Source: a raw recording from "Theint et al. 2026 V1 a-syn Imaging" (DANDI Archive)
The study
Lewy body dementias involve alpha-synuclein aggregates in cortical neurons and impaired visual perception. Thy1-jRGECO1a mice received alpha-synuclein pre-formed fibrils, which seed aggregates, or a control solution in primary visual cortex (V1), and were imaged awake through a cranial window over the following months.

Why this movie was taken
It is one of many recordings of spontaneous or visually evoked activity, not chosen for what it shows. Awake head-fixed mouse 307, upper layers of V1, 1 month after injection; fibrils or control is not stated. jRGECO1a, a red calcium indicator, brightens when neurons and their processes fire; aggregates are not reported. Left: fluorescence, fixed contrast. Right: same field, dF/F against each pixel's 30th percentile in this clip, black 0% to white +60%; faint flickering grain is photon noise. By protocol, gratings in one of 8 directions drifted for 1 s, with 3 s of gray between; onset times and directions are unknown. The clip is a 59.6 s excerpt, 150 frames 0.4 s apart, each averaging 4 raw frames (10 Hz). Pixels 1.1 µm. Frames were rigidly aligned and smoothed; motion in depth and bleaching are uncorrected.

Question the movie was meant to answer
What activity, if any, do V1 neurons and processes show during grating presentation, and where and when?

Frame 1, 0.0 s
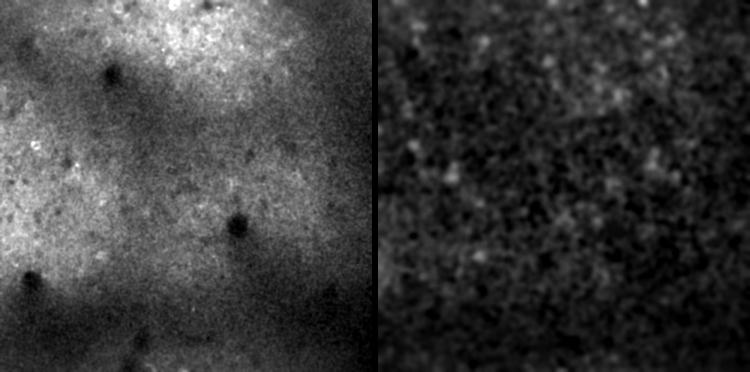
This is the upper-layer neuropil of V1 in an awake mouse, where Thy1-driven jRGECO1a fills excitatory, mainly pyramidal, neurons and their dendrites and axons. When these cells spike, voltage-gated channels admit calcium, which binds the indicator and brightens it; synaptic input can also raise calcium in dendrites. Fluorescence then falls as calcium is pumped out and the indicator releases it. In V1 of Thy1-jRGECO1a lines the somatic signal halves within about 0.11 to 0.18 s of a visual response (PMC6181368), so at 0.4 s per frame a bright cell has been spiking very recently. In mouse V1, a drifting grating typically recruits a sparse set of neurons tuned to its direction, and the movie asks which elements respond here, a month after fibril or control injection.

The tissue is already diffusely above its usual level, by about 6% over the whole field, so many processes probably carry some extra calcium. The fine bright texture is mostly densely packed processes, with a few ring-shaped cell bodies whose nuclei probably contain little indicator. The large round voids are probably vessels plunging through the plane, and the broad dim bands probably lie beneath surface vessels that absorb light. A few isolated spots, about the size of a small soma or a process cluster, sit modestly above this background, suggesting weak local activity. One frame cannot show whether the diffuse signal is rising or falling, or whether a grating is on.

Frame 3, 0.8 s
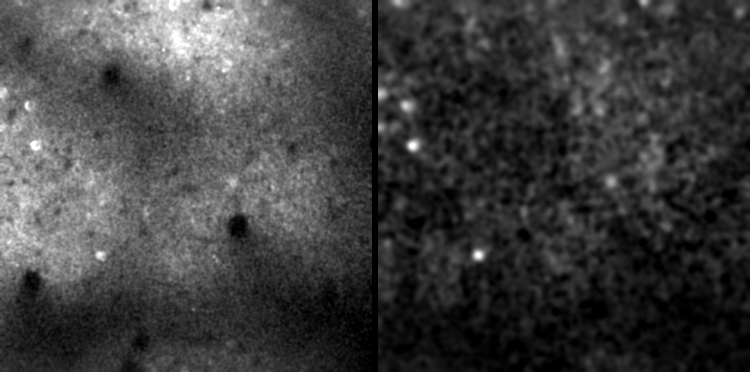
A few V1 neurons are now active on top of a rise in the shared neuropil. The diffuse signal reaches about 8% above its usual level at 0.4 s and stays there at 0.8 s across the field, as expected when many dendrites and axons load with calcium together. Two small, separated cell bodies, one clearly ring-shaped, stand out from it. They brighten together by 0.4 s and are still bright at 0.8 s, so each probably fired a burst lasting into that frame. The weak dF/F spots at these two cells in the first frame were therefore probably the start of rises rather than decaying activity. By 0.8 s a second ring-shaped cell near the first has joined them, with signal beside it at the field edge, so recruitment is staggered.

Two spots in the upper neuropil appear only at 0.4 s. The pattern of cell outlines is unchanged, so brief calcium events in small cells or processes are likelier than a depth shift. A few bright somata within a broad neuropil rise would suit a grating response, but arousal or spontaneous activity could produce the same picture.

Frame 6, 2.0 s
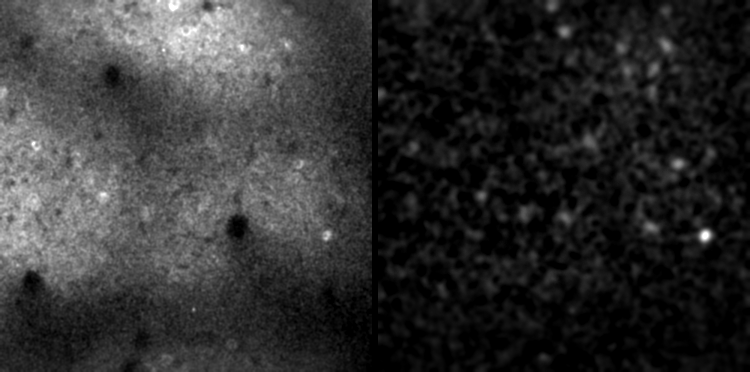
Activity has passed from the first few V1 neurons to a different sparse set on the opposite side of the field, as the shared neuropil signal falls from about 7% above its usual level to near baseline by 1.2 s. The two early cells lose most of their signal in the same step, while their later-recruited neighbour stays bright at 1.2 s and fades by 1.6 s. At 1.2 s several soma-sized spots appear elsewhere; most weaken quickly, but one ring-shaped cell peaks around 1.6 s and then declines. Below it, another ring-shaped neuron climbs from faint at 1.2 s to the strongest signal at 2.0 s, as expected if successive spikes add calcium faster than it is cleared.

Losses this fast suit the indicator, whose signal in Thy1 lines halves in less than half a frame (PMC6181368), so little remains 0.4 s after spiking stops. Cell outlines stay fixed throughout, so a change of depth is not needed to explain which cells appear and disappear. Staggered firing does not reveal grating timing.

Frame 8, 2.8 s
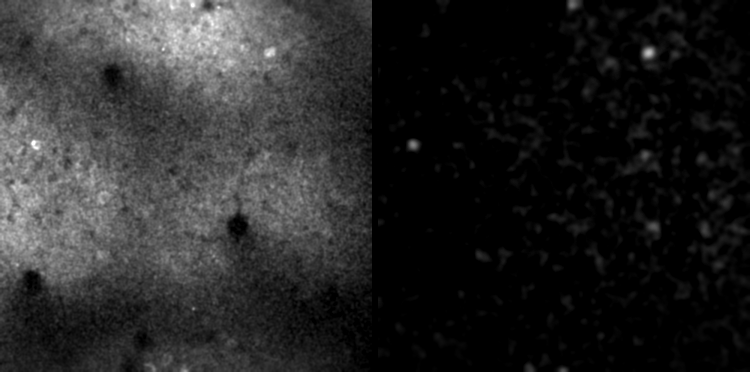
V1 activity stays sparse and keeps changing hands, while the neuropil falls to about 5% below its usual level by 2.8 s. The neuron that was strongest at 2.0 s drops to less than half by 2.4 s and is nearly gone at 2.8 s, a course that clearance after a burst explains. The ring-shaped cell above it brightens again at 2.4 s to about its earlier peak, probably a second burst, and is gone at 2.8 s. At 2.8 s a different soma in the upper neuropil appears within one frame. Meanwhile, a persistently bright ring-shaped cell on the opposite side strengthens gradually as the neuropil around it darkens, so local calcium entry is its likeliest cause.

The diffuse signal falls most on that same side, by about 6% against 2% on the other. Less shared synaptic and axonal activity could explain this. Blood may add to it, since gratings dim even calcium-insensitive GFP in V1 neurons under two-photon imaging (PMC12119086). Cell outlines keep their contrast, which argues against a tilt or depth shift. No synchronous onset marks a grating.

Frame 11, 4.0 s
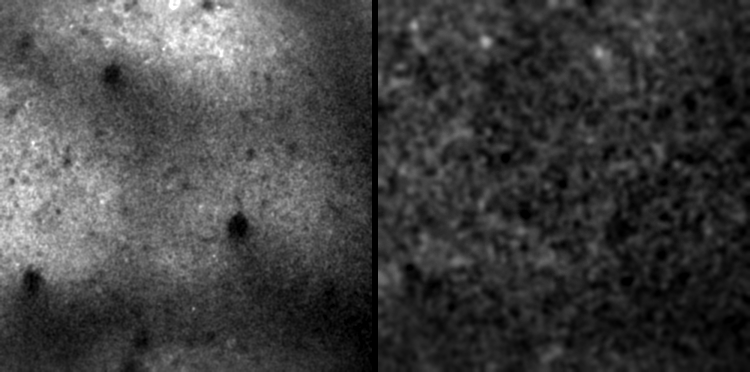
The V1 neuropil is now rising together, while the active somata change again. From 2.8 s the diffuse signal recovers to its usual level by 3.2 to 3.6 s, first on the side that had darkened most, and by 4.0 s it jumps to about 8% above it across the field. Shared synaptic input and axonal firing could load many fine processes with calcium this way, whether driven by a grating, arousal or movement. In other V1 recordings, neuropil responds to gratings more reliably than the somata beside it (PMC5519560). This rise follows the first peak by about 3.6 s, close to the trial interval, but two rises cannot establish a rhythm.

At 3.2 s a few separated somata brighten, including one beside the central vessel and one in the lower neuropil. These two persist at 3.6 s and fade by 4.0 s, consistent with short bursts, while other spots appear in the upper neuropil. The persistently bright ring-shaped cell dims at 3.2 s and is at baseline by 3.6 s, as calcium clearance would produce; its resting ring is still brighter than its surroundings, so it has not left the plane.

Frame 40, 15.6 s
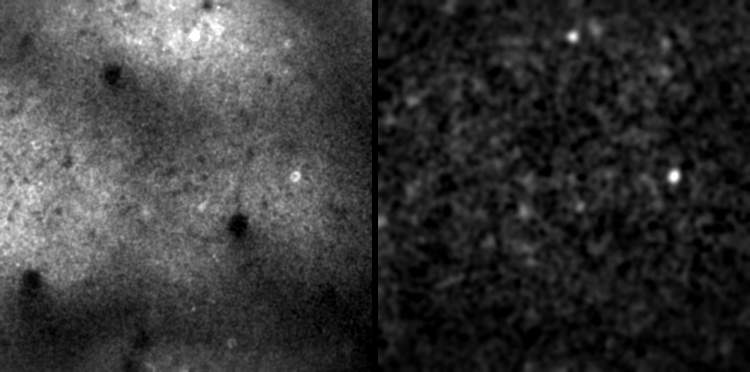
V1 still encodes activity in a few neurons at a time, but the shared neuropil now rises and falls across the whole field about every 4 s. After the rise at 4.0 to 4.4 s, it is raised again at 8.0 to 8.4 s and at 12.0 s, by about 6% and 9%, for only one to three frames each. It then dips to about 9% below its usual level at 9.6 and 13.2 s and recovers within a second or two. Successive peaks match the trial interval, so grating-driven input is a good candidate, although trial-locked arousal could share that timing. Cell outlines keep their contrast in the troughs, so a pause in shared activity or a blood-volume change is likelier than a field-wide depth shift.

Individual cells stand out from it. One soma in the upper neuropil is very bright at 11.6 s and nearly gone by 12.4 s. One ring-shaped neuron near the field edge stays active from before 11.6 s, is strongest at 12.0 to 12.8 s and fades by 14.4 s, suited to repeated spikes and then calcium clearance. Another appears at 13.2 s during the trough, dims, and returns more strongly at 14.4 s, probably a second burst. By 15.6 s, a ring-shaped neuron beyond the central vessel and another soma in the upper neuropil dominate.

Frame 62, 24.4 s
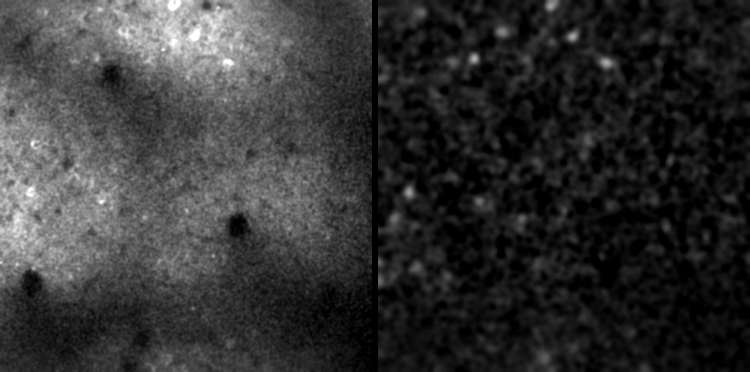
V1 activity is again carried by a few neurons firing in turn, against a shared background that keeps rising about every 4 s. The neuropil is raised at 16.8 s, more weakly around 20.0 s and again at 24.0 s, by about 8%, 4% and 7.5%, with troughs between. At 16.8 s about a dozen separated somata, mostly in the upper neuropil and near the field edge, brighten with it, the broadest recruitment so far; a tuned response to one grating could look like this, as could arousal.

The ring-shaped soma beyond the central vessel is quiet by 20.4 s. A different ring-shaped neuron, near the field edge on the opposite side, is then strongest and stays bright at 20.8 s while the neuropil darkens, so local spiking probably loaded it with calcium. Its ring is still in plane at 24.4 s but back near baseline.

At 21.6 s nearly the whole field is about 12% below its usual level, the deepest trough so far, and it recovers by 22.8 s. Cell outlines keep their contrast there, so a pause in shared input or a blood-volume change fits better than movement. A mid-field soma flares for one frame at 22.4 s. By 24.0 s several upper-neuropil somata are bright together, including the one active at 15.6 s, and most outlast the neuropil rise at 24.4 s, suggesting continued spiking.

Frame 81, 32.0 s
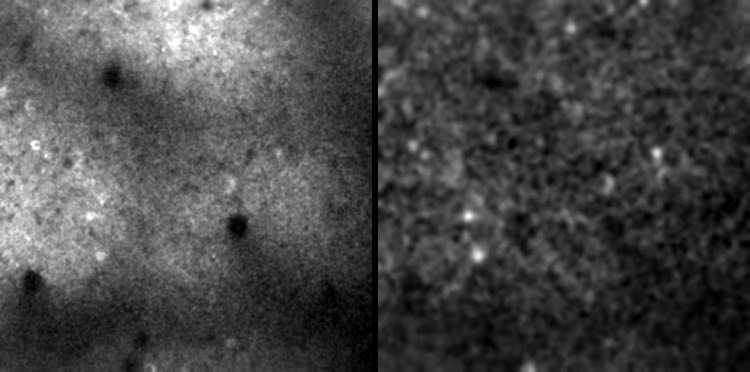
V1 still passes activity among a few neurons, while the shared neuropil rises twice more on its roughly 4 s schedule. At 25.2 s two mid-field somata, one beside the central vessel, flare together between neuropil rises. The neuropil is near baseline at 28.0 s and raised across the field at 28.4 s, when a ring-shaped soma near the field edge flares; its ring was already in plane while quiet, so spiking is likely. That cell fades by 29.6 s, as a soma at the lower margin becomes strongest and then declines.

An upper-neuropil soma active from 29.2 s stays above baseline through the near field-wide trough at 30.4 s and peaks again at 30.8 s, so local calcium entry opposes the shared fall. It dims by 31.6 s, as clearance after a second burst would produce.

By 32.0 s the neuropil is about 11% above its usual level and two somata near each other appear. Rises at 24.0, 28.4 and 32.0 s continue the 4 s spacing. The one dark patch left in the field is the inside of a vessel, which holds no indicator and stays dark while the tissue brightens, so the rise comes from the tissue rather than from stray screen light.

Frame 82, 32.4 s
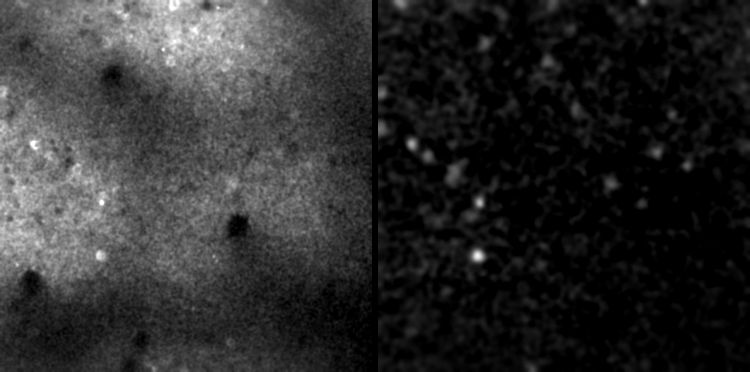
The shared neuropil signal collapses within one frame, leaving a few V1 somata above baseline. From 32.0 to 32.4 s, the diffuse rise drops from about 11% above the usual level to just below it, most completely on the side around and beyond the central vessel. With an indicator that halves in less than 0.2 s in Thy1 lines (PMC6181368), a fall this fast is what a brief volley of shared input would leave once it stops. Cell outlines keep their full contrast across the drop, so movement in depth is not needed.

Of the two somata that had just appeared, the lower grows brighter against this fall, making recent spiking its likeliest cause. The upper one loses most of its signal, as expected if its burst has ended, while a smaller spot just above it strengthens; this is a separate element, not calcium spreading between them. Two small bright cells near the field edge also persist.

The brevity of the rise does not count against a grating response, because a short volley at stimulus onset would look the same.

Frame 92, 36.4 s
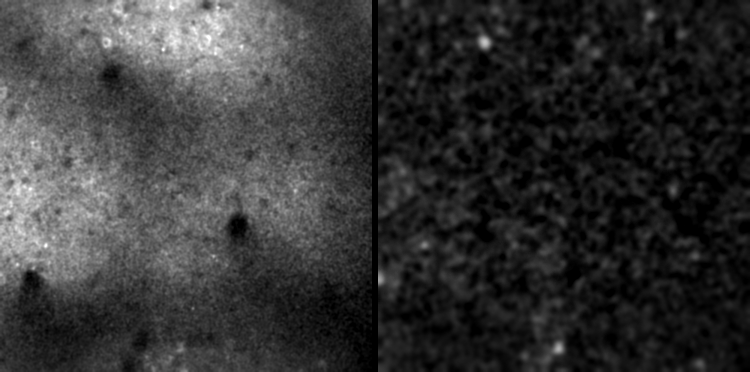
V1 firing moves from one side of the field to the other through another field-wide trough, nearly stops, and then the neuropil rises again 4 s after its last peak. The lower of the two somata fades in steps from 32.4 to 33.6 s, staying in place while the neuropil around it darkens, and is near baseline by 34.4 s. That decline is slower than the indicator alone would give, so a few more spikes probably sustained it. Above it, beside the small spot seen at 32.4 s, a ring-shaped soma is strong at 33.2 s, then dims with its ring still in plane.

The neuropil is about 8% below its usual level at 32.8 and 33.6 s, yet at 33.6 s a soma beyond the central vessel brightens and a ring-shaped cell at the far margin begins to rise. That cell is much stronger at 34.4 s, alongside three other separated somata. Most of this is gone by 35.2 s, and only weak spots remain at 35.6 s.

At 36.0 s the neuropil jumps to about 9% above its usual level across the field, with an upper ring-shaped soma and one near the lower edge, and by 36.4 s it is already mostly back. The peaks at 32.0 and 36.0 s are one trial interval apart, which supports a trial-locked drive.

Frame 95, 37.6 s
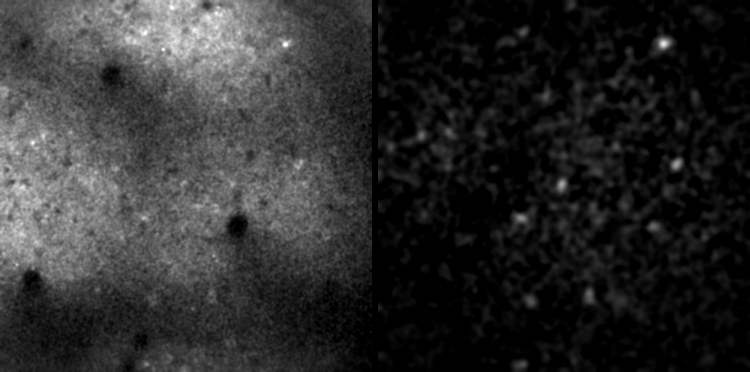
V1 firing moves again, from an upper-neuropil neuron to two cells on the far side of the central vessel. The ring-shaped soma active at 36.4 s dims by 36.8 s, along with a soma near the lower edge. By 37.2 s a soma beyond the central vessel flares within one frame, then weakens but stays in place at 37.6 s. Well above it, another is modest at 37.2 s and strongest at 37.6 s. These offset rises are best explained by separate short bursts, with calcium still building in one as it clears from the other.

The neuropil drifts from slightly above its usual level at 36.4 s to slightly below it at 37.2 s and recovers only weakly, mainly around and beyond the central vessel, completing the decay of its last rise. The ring-shaped edge neuron opposite brightens at 36.8 s and is mostly dim again by 37.2 s with its ring still in place, so this is another short burst rather than a cell crossing the plane. Cell outlines keep their contrast here. These somatic responses come one to two seconds after the neuropil peak and do not share an onset, so they cannot be assigned to a grating.

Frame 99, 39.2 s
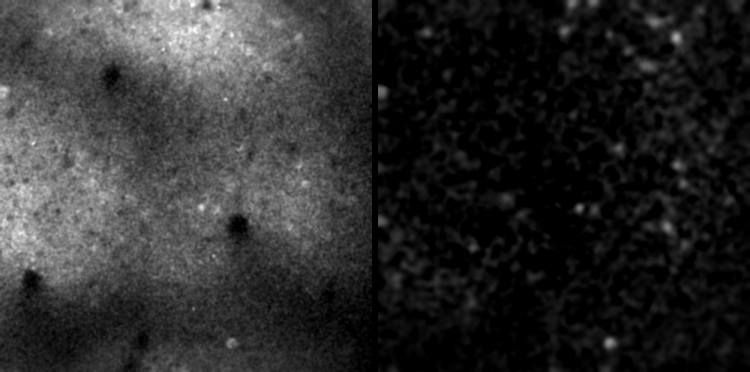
V1 hands its firing to another sparse, widely separated set of neurons, and several stay active together for about a second without a matching neuropil rise. The upper of the two cells beyond the central vessel dims at 38.0 s and is nearly gone by 38.4 s, while the lower one disappears sooner. A mid-field soma that was weak at 37.6 s strengthens at 38.0 s, as a ring-shaped neuron near the lower edge switches on. Both remain bright through 38.8 s, joined by a cell at the far margin and one in the upper neuropil by 38.4 s.

Repeated spikes must sustain these signals, since the indicator would lose most of a single burst within a frame. The case is best in the lower neuron, whose ring stays in place and dims only partly by 39.2 s. The mid-field soma loses most of its signal by then, as clearance would produce, while other cells start opposite.

This firing begins about 2 s after the neuropil peak at 36.0 s and lasts while the neuropil stays flat near its usual level. These neurons are therefore not simply following the shared drive: they may fire to grating offset, during gray or spontaneously.

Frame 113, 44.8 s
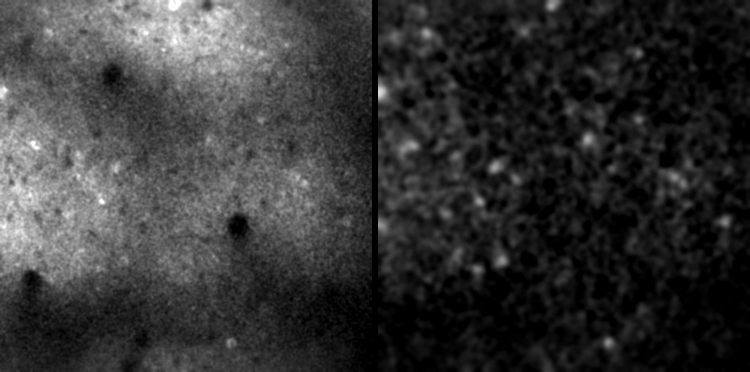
V1 firing moves to neurons along one side of the field while the neuropil shows first a one-sided rise and then another field-wide one. After only a small rise at 40.0 s and a trough at 40.8 to 41.2 s, the ring-shaped neuron near the lower edge flares again at 41.6 s, fades by 43.2 s with its ring in place and partly recovers by 44.8 s, probably from further bursts. At 42.0 to 42.4 s the neuropil rises by about 7 to 9% on the side opposite the central vessel and hardly at all beyond it, and at 42.4 s three separate cells near that edge brighten. Only the middle one stays clearly bright at 42.8 s, so it is the best candidate for spiking. Cell outlines lose some contrast at 42.0 s, so a small movement may contribute to that frame.

As the neuropil darkens, a soma beside the vessel on that side becomes very bright at 43.2 to 43.6 s, weakens by 44.0 s and is near baseline by 44.4 s, as strong calcium entry and clearance would produce.

The neuropil then rises over the whole field to about 11% at 44.4 s and mostly falls by 44.8 s. This rise, and the small one at 40.0 s, keep the 4 s spacing; the one-sided rise at 42 s falls between them and is probably a separate, local event.

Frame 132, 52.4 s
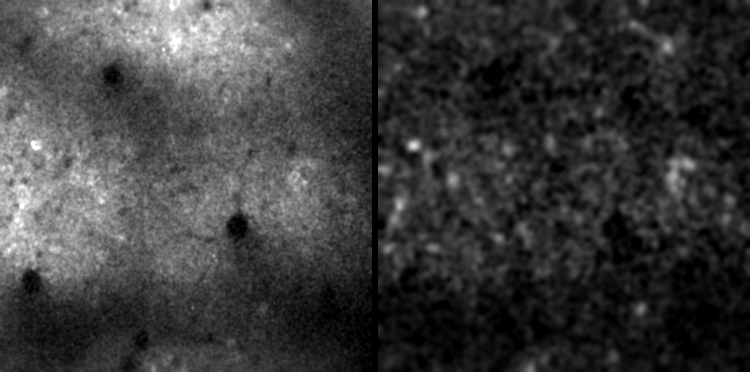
V1 firing remains sparse and staggered, and several neurons are now brightest between two strong neuropil rises. The neuropil is raised over the whole field at 48.0 to 48.8 s, reaching about 11% at 48.4 s with many somata above it, falls 2 to 5% below its usual level from 49.2 to 51.6 s, and rises again by about 7% at 52.0 to 52.4 s. The two rises keep the 4 s spacing. The ring-shaped soma near the field edge brightens with both and sits at its resting level between them, which is how a cell driven along with the neuropil would behave.

Other cells do the opposite. A neuron beyond the central vessel is bright from 49.2 to 50.8 s, dims by 51.2 s and flares again at 52.0 s, probably in separate bursts. The soma beside the vessel near the edge fires strongly again at 50.4 to 51.2 s, and the ring-shaped lower-edge neuron strengthens to a peak at 51.2 s with its ring in place. Cell outlines keep nearly full contrast throughout the trough, so these are better read as real firing during low shared input than as cells entering the plane. Brief losses of outline contrast at 45.6 and 46.8 s, before the first rise, suggest small movements there.

The spacing supports trial-locked drive, but grating onsets remain unknown.

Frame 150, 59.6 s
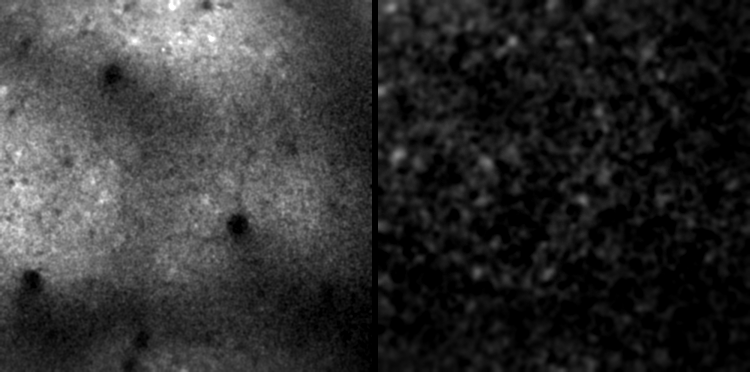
V1 neuropil rises once more on schedule, a local burst follows on one side, and activity then falls almost silent. The neuropil is below its usual level from 53.6 to 55.6 s, jumps to about 8% above it across the field at 56.0 s, 4 s after the rise at 52.0 s, and is below it again by 57.2 s. At 57.6 s, about four separated somata flare on the side opposite the central vessel, and neuropil rises by about 7% there while the far side stays about 3% below its usual level. This resembles the one-sided event at 42 s and comes between field-wide rises, so it is probably local recruitment, whether spontaneous or after a stimulus. Cell outlines keep their contrast, so a tilt in depth is not needed.

The cells' later courses differ. One soma stays bright through 58.4 s and is gone by 58.8 s, making it the best candidate for repeated spikes. Another, near the field edge, peaks at 58.0 s. Two more drop within one frame, as the indicator's fast decay allows, and the ring-shaped edge neuron among them returns at 58.4 s. A different edge cell is strong at 59.2 s and weaker at 59.6 s.

Sparse, staggered somatic activity and a neuropil rise about every 4 s are the clearest results; which gratings drove them, if any, cannot be read here.

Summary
In upper-layer V1, spiking admits calcium that brightens jRGECO1a, first in the firing neuron and, when many processes are active, in the shared neuropil. Two kinds of activity run side by side. The neuropil rises across the whole field by about 4 to 11%, for one to three frames, near 0.4, 4.0, 8.4, 12.0, 16.8, 20.0, 24.0, 28.4, 32.0, 36.0, 40.0, 44.4, 48.4, 52.0 and 56.0 s. The mean interval is 3.99 s, and every cycle has a rise, weak only near 20 and 40 s. A dip, on average about 4% below the usual level, follows 1 to 2 s later. Two extra rises, near 42 and 57.6 s, are confined to one side.

Single neurons are sparser and less regular: a few are bright at once, and the set changes within seconds. Recruitment was broadest at 16.8 s, when about a dozen somata brightened together. A ring-shaped neuron near the field edge brightened with most neuropil rises. A ring-shaped neuron near the lower edge fired mostly between them, notably at 17.2 to 19.2, 22.0 to 23.2, 38.0 to 39.6, 41.2 to 45.6 and 49.2 to 51.6 s.

Cells often vanish within a frame because the indicator's signal halves in 0.11 to 0.18 s in Thy1 lines (PMC6181368). The pattern of cell outlines stays nearly constant, except for small losses at 42.0, 45.6, 46.8 and 59.6 s, so depth motion explains little of what is seen.

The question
The movie answers where and when, but not to which stimulus. The field-wide neuropil rise repeats at the 4 s trial interval, and the average cycle accounts for about half of the variance in mean brightness. The same rhythm is present in the three other grating recordings compared, including one of this mouse at 4 months, and absent from two black-screen recordings, one of them this mouse, so it very probably follows the trials. Screen light is unlikely, because the rise scales with tissue brightness and hardly appears inside vessels. Trial-locked arousal or running could still contribute, and without onset times the delay from grating to response is unknown. Somatic onsets are only modestly concentrated at the neuropil rises, about 1.25 times chance, so much of the somatic firing is loosely timed or spontaneous. Tuning cannot be measured without directions. Individual dendrites and axons are not resolved securely, and fibril effects cannot be judged.

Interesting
1. The shared signal keeps trial time better than most single neurons do. In other V1 recordings, neuropil responds to gratings more reliably than neighbouring somata (PMC5519560), and each patch here probably averages many processes in the same way. The rhythm is very certain, its visual origin probable. Align neuropil to logged onsets, with pupil and running records and blank trials.

2. The edge neuron brightens above its surroundings in about 12 of 15 cycles, with unequal strength, and barely responds near 24 and 40 s. This could reflect direction tuning or variable arousal. I am confident it is active, since its ring is in plane both quiet and bright, but not that it is tuned. Compare neuropil-corrected responses across repeats of each direction.

3. Some neurons, clearest in the lower-edge cell, fire while the neuropil is flat or low. They may respond to grating offset, fire during gray or fire spontaneously. Their independence from the neuropil is fairly certain; their timing relative to stimuli is unknown. Vary grating and gray durations and test whether their firing follows offset. The neuropil dips themselves may be partly vascular, since gratings dim even calcium-insensitive GFP in V1 (PMC12119086); a calcium-independent red label would test this.

